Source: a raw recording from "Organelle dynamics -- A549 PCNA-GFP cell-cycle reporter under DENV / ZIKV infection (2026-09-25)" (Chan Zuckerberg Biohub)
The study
Live A549 human lung adenocarcinoma cells, endogenously tagged with PCNA-GFP, were left uninfected or infected with Dengue or Zika virus at MOI 5 (70,000 cells seeded per well) and imaged in 3D on the mantis correlative label-free and light-sheet microscope. The collection pairs label-free imaging with a cell-cycle reporter under infection; 33 fields were filmed per condition.

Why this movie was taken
It is one field of the uninfected control, well C2, and was not chosen for what it shows, so it may be uneventful. Left panel: fluorescence, white = PCNA, a DNA replication focus (S-phase) reporter. Right panel: label-free phase of the same field, one plane. There are 91 frames, 30 min apart, from 3 h to 48 h after the other wells were infected; 0.227 µm per pixel. The fluorescence is a projection that may not span the cells' whole depth, reduced in size, shown at fixed contrast with gamma 0.55; the brightest parts can saturate. Bleaching, drift and focus are uncorrected. Virtual-stain channels are not shown. Fields of one well can overlap, so they are not independent replicates.

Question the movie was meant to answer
Without infection, how do the PCNA signal and the cells' appearance in phase behave over these 45 h?

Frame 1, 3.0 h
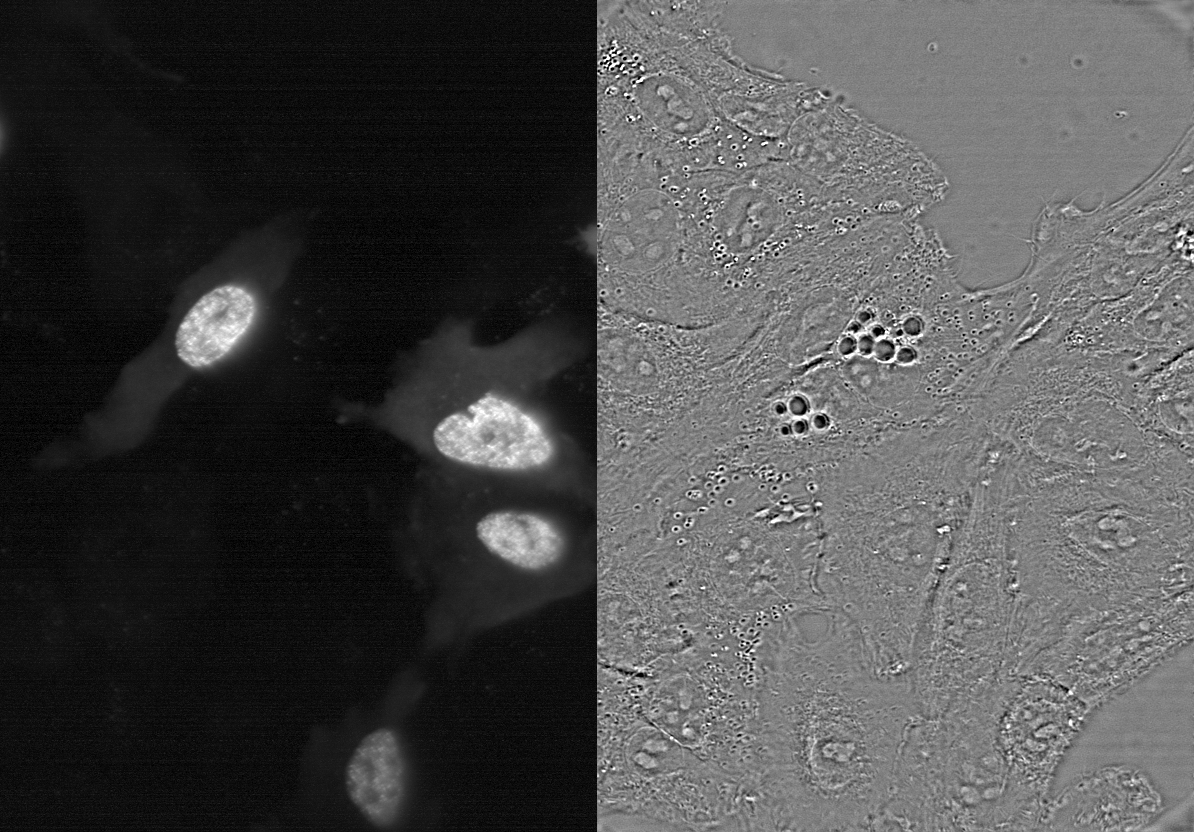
These are A549 cells, an alveolar epithelial cancer line, growing as a spread sheet that has not yet closed over the gaps at two edges. PCNA is the ring-shaped clamp that holds DNA polymerase on its template. In G1 and G2 it is mostly diffuse in the nucleus. In S phase it gathers into replication foci, typically many and fine early on, around the nuclear rim and nucleoli in mid S, and few and large late, before dispersing again. Following it over 45 h should show whether uninfected cells keep cycling, the baseline for judging Dengue and Zika.

Only four nuclei clearly in view carry PCNA-GFP, one of them at about half the strength of the rest, although phase shows many more nuclei with distinct nucleoli. In a dim cell near the upper-left one, the faint signal is weaker over the nucleus than over the cytoplasm, the reverse of PCNA. Such cells therefore probably lack a working tagged allele, though quiescent cells with almost no PCNA remain possible. The bright nuclei are finely mottled with darker patches that probably mark nucleoli. This fits early to mid S phase, but uneven chromatin could look similar, so the pattern's later evolution matters. One nucleus is deeply notched. Weak cytoplasmic signal outlines some of these cells.

No cell is obviously rounded for mitosis. Many hold small refractile granules, probably lipid droplets or lamellar-type bodies, and two central clusters contain much larger droplets or vacuoles.

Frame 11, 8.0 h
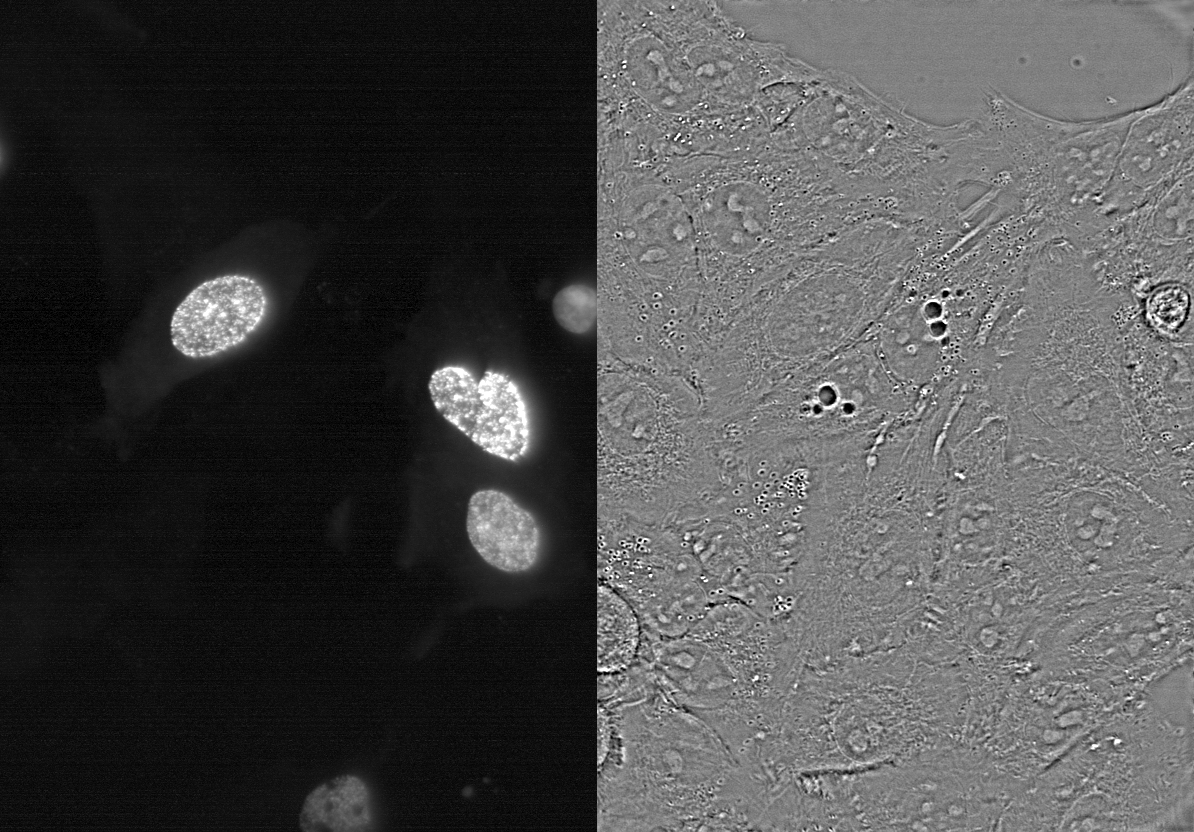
Two of the PCNA-bright cells are moving through S phase. In the upper-left nucleus and the notched one, fine mottling resolves over about 5 h into discrete bright foci, many at the rim, and the dark nucleolar areas become less obvious. This fits PCNA clamps concentrating at later-replicating domains in mid S, and static uneven chromatin now looks unlikely. The notched nucleus also cleaves more deeply into two lobes. The nucleus beside it stays nearly smooth, so the cells are not synchronised.

Dim cells are dividing too: one formed a paired, rounded figure consistent with cytokinesis at 4.0 h, another rounded up on retraction fibres at 4.5 h, and rounded cells sit at the left edge now. Quiescence therefore cannot explain all the dim cells; low or absent tagged PCNA is likelier.

At the right edge, a diffusely labelled cell has rounded over hours, slow for normal mitosis; stress or poor adhesion is possible. The sheet has advanced into both gaps. Fewer large droplets are visible, perhaps through consumption, fusion or leaving the plane.

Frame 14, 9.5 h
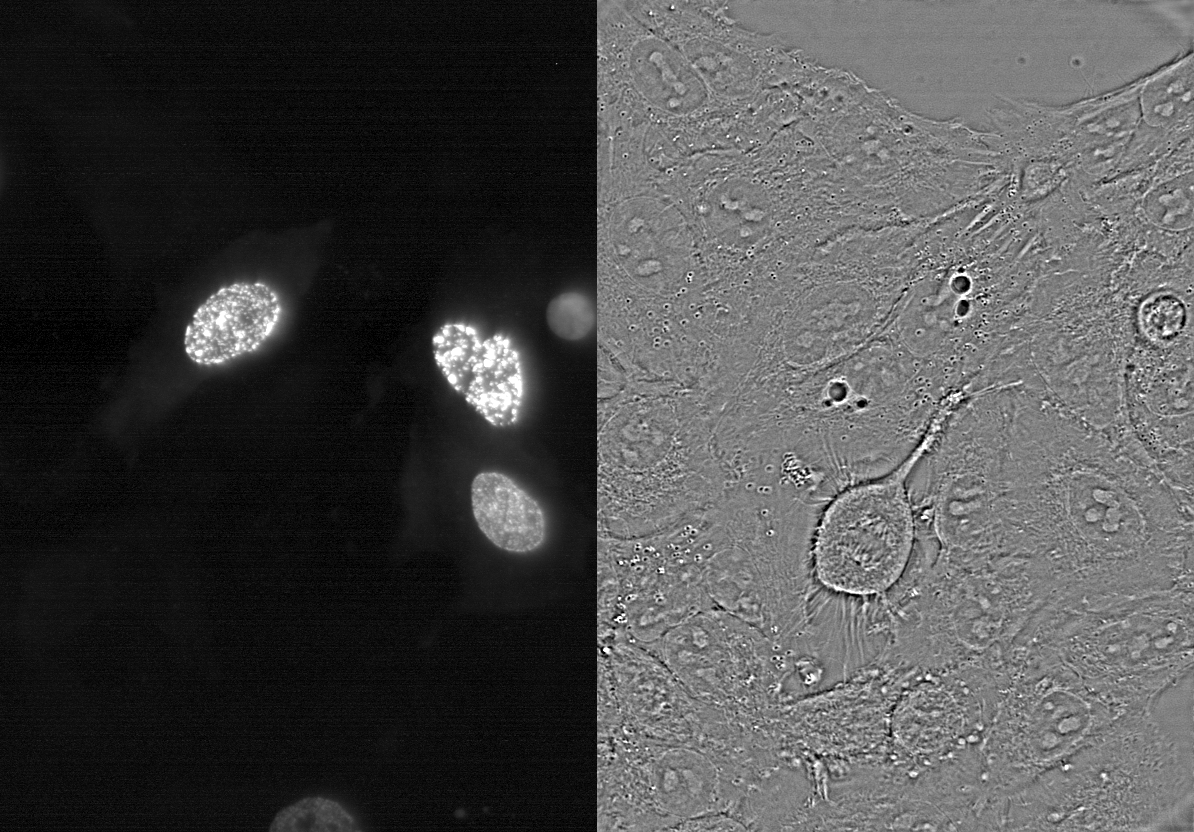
Two cells push deeper into S phase. In the notched nucleus PCNA foci become coarser and brighter, with wider dark spaces between them, and the upper-left nucleus follows with less coarse foci. This probably reflects clamps collecting where large, late-replicating heterochromatin domains are being copied, a mid-to-late S pattern, though saturation in the notched nucleus may exaggerate focus size. The nucleus beside it still lacks large foci and shows only faint mottling and a thin rim, so its phase stays uncertain.

Cells with no visible PCNA-GFP keep dividing. One near the lower edge is round on retraction fibres at 9.0 h, and by 9.5 h a granular, widening, lumpy-edged body occupies its place, probably anaphase or daughters respreading. Its upper neighbour, still flat at 9.0 h, is round by 9.5 h, held by retraction fibres and a long tail, as expected at mitotic entry. The labelled right-edge cell stays round without dividing, which makes normal mitosis still less likely.

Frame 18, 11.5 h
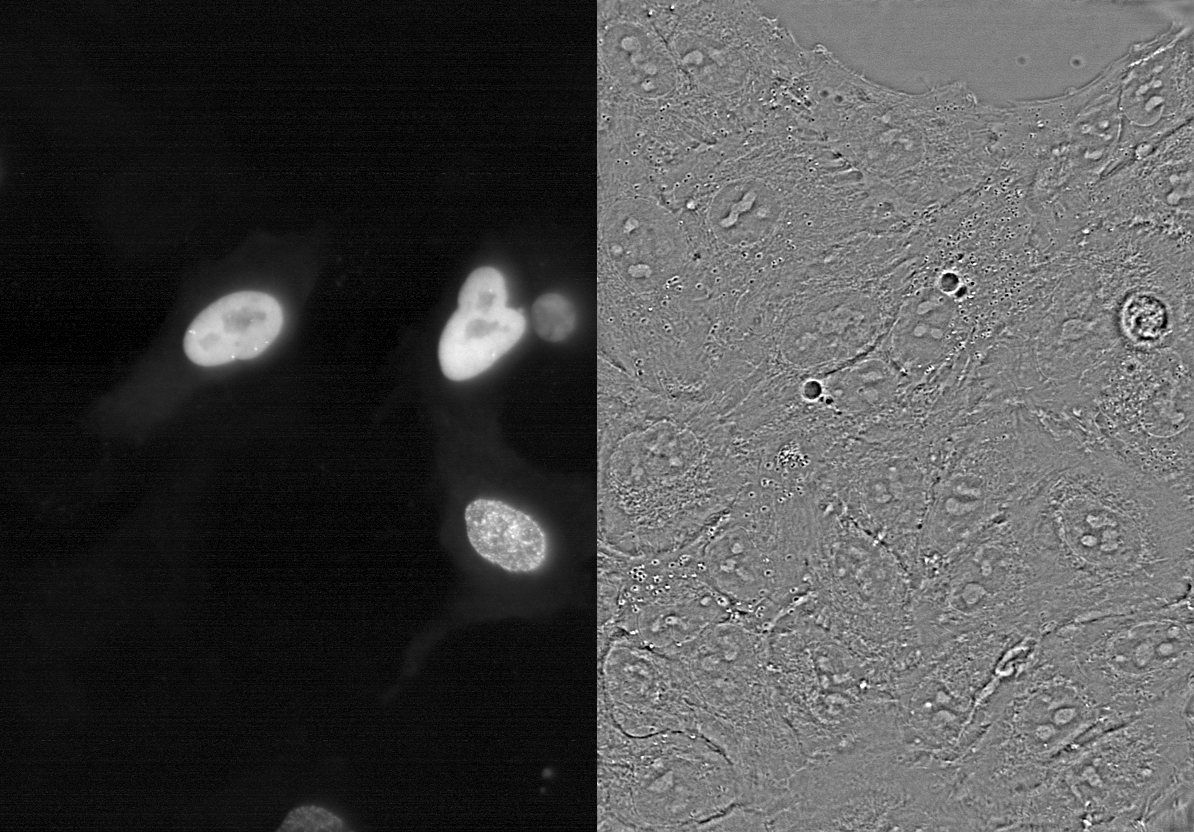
Two cells finish DNA replication and enter G2. The notched nucleus carries large, coarse PCNA foci at 10.5 h, but by 11.0 h only a few specks remain in an evenly bright nucleoplasm with dark nucleoli. The upper-left nucleus follows about half an hour later, its foci thinning at 11.0 h and almost gone now. After hours of coarsening, the last heterochromatin domains probably finish within a short window. Clamps then come off DNA, in other cells largely through the ATAD5 unloader (PMC11563871), and free PCNA fills the nucleoplasm. The summed nuclear signal does not rise as the foci vanish; it falls slightly. The brighter nucleoplasm is therefore mainly redistributed clamps rather than new synthesis, although saturation hides some of the earlier focal signal.

The neighbour below develops a sharper fine-focal pattern with a brighter rim, so it is now convincingly in S phase, probably early to mid.

The unlabelled cell that was round at 9.5 h is flat by 10.0 h, and two nuclei now lie there, probably daughters, although their separation was not caught. Another cell beside the lower gap is round at 10.0 h and blebbed and respreading at 10.5 h, as after division. The sheet has nearly closed that gap. The right-edge cell stays round and looks coarsely vesiculated, increasingly suggesting damage.

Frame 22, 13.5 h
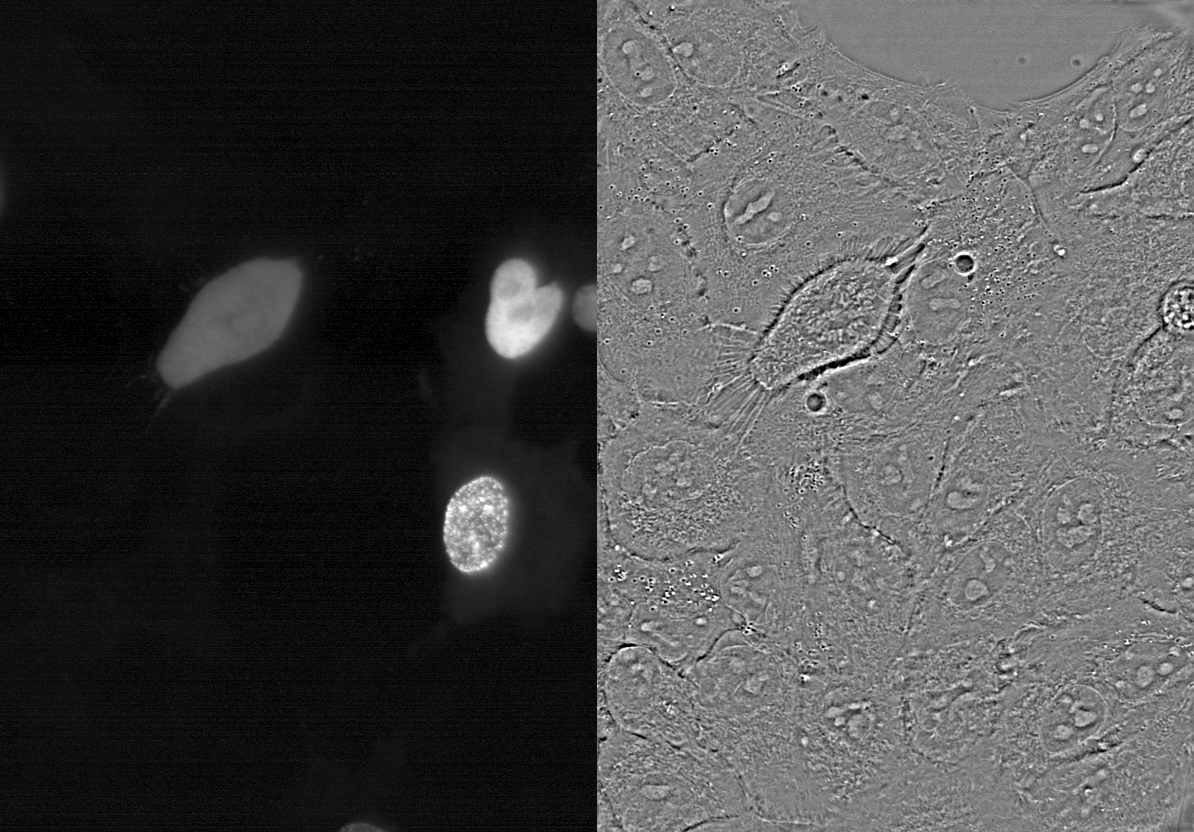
The upper-left cell has entered mitosis. At 13.0 h PCNA-GFP still fills an intact nucleus with dark nucleoli. By 13.5 h the protein is dimmer and spread through the whole contracting cell body, so the nuclear envelope opened in that half hour. Nuclear PCNA spreading into the cytoplasm explains much of the dimming, as in other cells at envelope breakdown (PMC5464964). Spreading alone should leave the whole-cell total unchanged, yet the captured total falls by about 40%. The thickening cell probably rises partly out of the imaged depth; loss of protein cannot yet be excluded. The cell has pulled in from its neighbours on retraction fibres, and phase no longer shows a clear nuclear outline or nucleoli. It is still elongated, so this is probably prometaphase with rounding incomplete.

This cell took only about 2 h from losing most of its foci, a short G2. A few rim specks lingered after 11.5 h, so the last replication may have finished slightly later.

The notched nucleus stopped replicating first yet stays intact and diffuse, so G2 length differs between cells. Its lower neighbour gains brighter foci and a studded rim, consistent with mid S.

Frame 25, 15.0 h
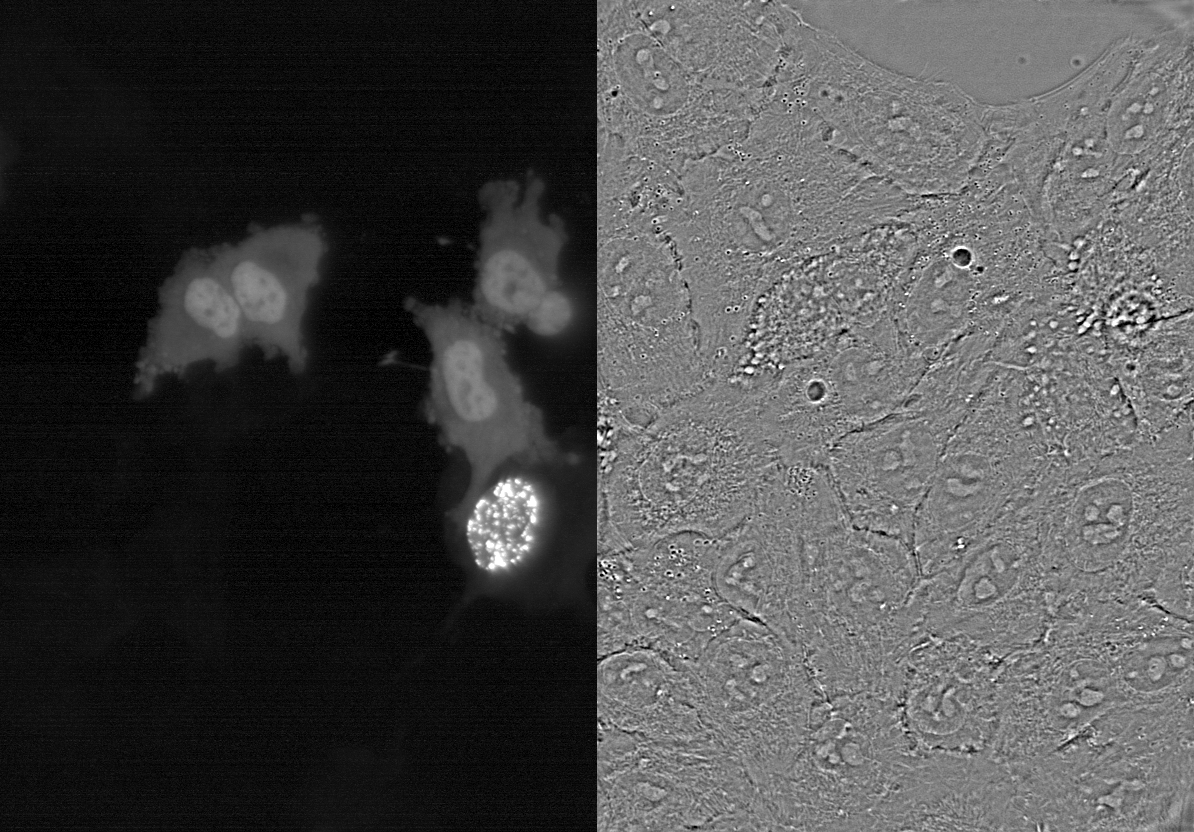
Both PCNA-bright cells that left S phase complete mitosis. At 14.0 h both are round, and a thin dark bar through the diffuse PCNA-GFP, clear in the upper-left cell and faint in the notched one, probably marks the metaphase plate, where compact chromosomes exclude the protein. By 14.5 h each is two blebbing daughters with nuclei visible again. The notched cell went from an intact nucleus to re-formed daughter nuclei in under 1 h, so its lobed shape did not prevent division. Its G2 lasted about 2.5 to 3 h, only modestly longer than its neighbour's.

The daughters then flatten, and their nuclei stand out more while small dark areas, probably re-forming nucleoli, sharpen. By 15.0 h the upper-left pair together regain almost 90% of their mother's signal just before mitosis. That is too fast for new synthesis, so the mitotic dimming was mostly cell shape and spreading, and PCNA survived division. The rebuilt envelopes are probably re-importing it, although much remains cytoplasmic. Smooth, focus-free nuclei fit early G1. One daughter of the notched cell again has an elongated, pinched nucleus.

The lower neighbour's replication foci coarsen and separate, consistent with mid-to-late S. The labelled round right-edge cell still has not divided.

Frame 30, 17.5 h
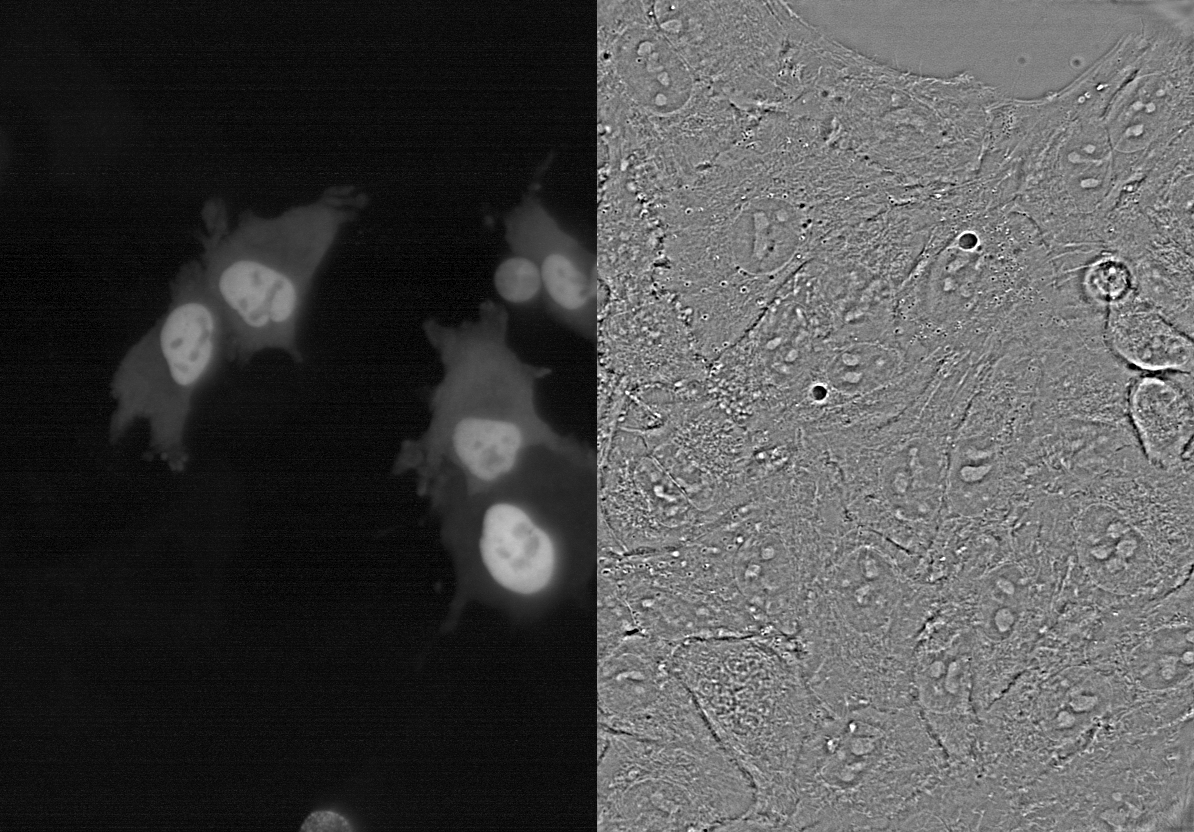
The lower PCNA-bright cell finishes S phase and enters G2. Its coarse foci collapse between 15.0 and 15.5 h to a few specks in a bright, diffuse nucleoplasm, almost none remain by 16.0 h and none by 16.5 h, the same abrupt ending seen in the other two cells. It is still intact at 17.5 h, about 2 h into G2.

The four labelled daughters stay focus-free, consistent with G1. The upper-left pair's nuclei enlarge and brighten as the cells move apart, probably through continued PCNA import, although synthesis could contribute. Of the notched cell's daughters, the lower one keeps pace in brightness, while the upper one, drifting toward the right edge, stays dimmer. Their nuclei bend, round up and pinch repeatedly, suggesting pliable nuclei deformed by migration or neighbours.

Unlabelled cells keep dividing: two are round at 16.0 h and paired by 16.5 h, and a third pair appears at the left edge at 17.0 h. The left-hand daughters respread quickly, while the right-edge pair is still poorly spread an hour later. A lower-left cell is contracting with its nucleoli obscured, probably entering mitosis.

The small round labelled cell still has not divided. A mottled PCNA-positive nucleus reappears at the lower edge from 15.5 h. It is probably the fourth labelled nucleus, which left there at 13.5 h; its phase is unclear.

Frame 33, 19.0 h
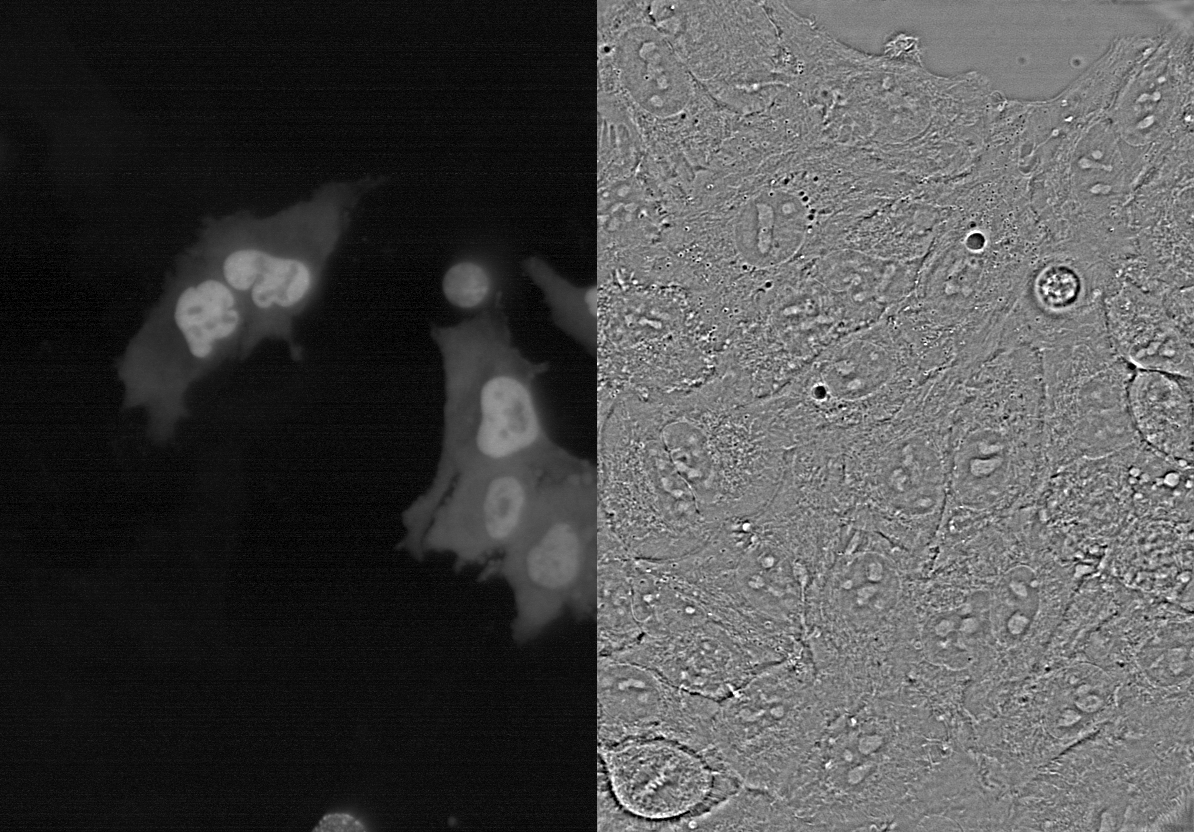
The lower PCNA-bright cell completes mitosis, about 2.5 to 3 h after losing its replication foci, a G2 like the notched cell's. At 18.0 h its nucleus is still closed, but the PCNA-GFP is finely mottled and the nucleoli have blurred in both channels. This suggests prophase rather than renewed replication: condensing chromosomes exclude free PCNA while nucleoli disassemble. By 18.5 h the envelope is open and PCNA fills the contracted cell. By 19.0 h two daughters are flattening, their small nuclei only slightly brighter than the cytoplasm, so PCNA re-import has probably just begun.

The older daughters remain focus-free, consistent with G1 lasting at least 4.5 h so far. The upper-left pair draw back together and their nuclei become deeply lobed, so lobing is not unique to the notched lineage and again looks mechanical.

The contracting lower-left unlabelled cell did divide, appearing as an hourglass pair at 18.0 h and respreading by 18.5 h. Another in that corner is now round with a central bar, probably a metaphase plate. The small labelled round cell shifts away from its neighbour, undivided and vesiculated.

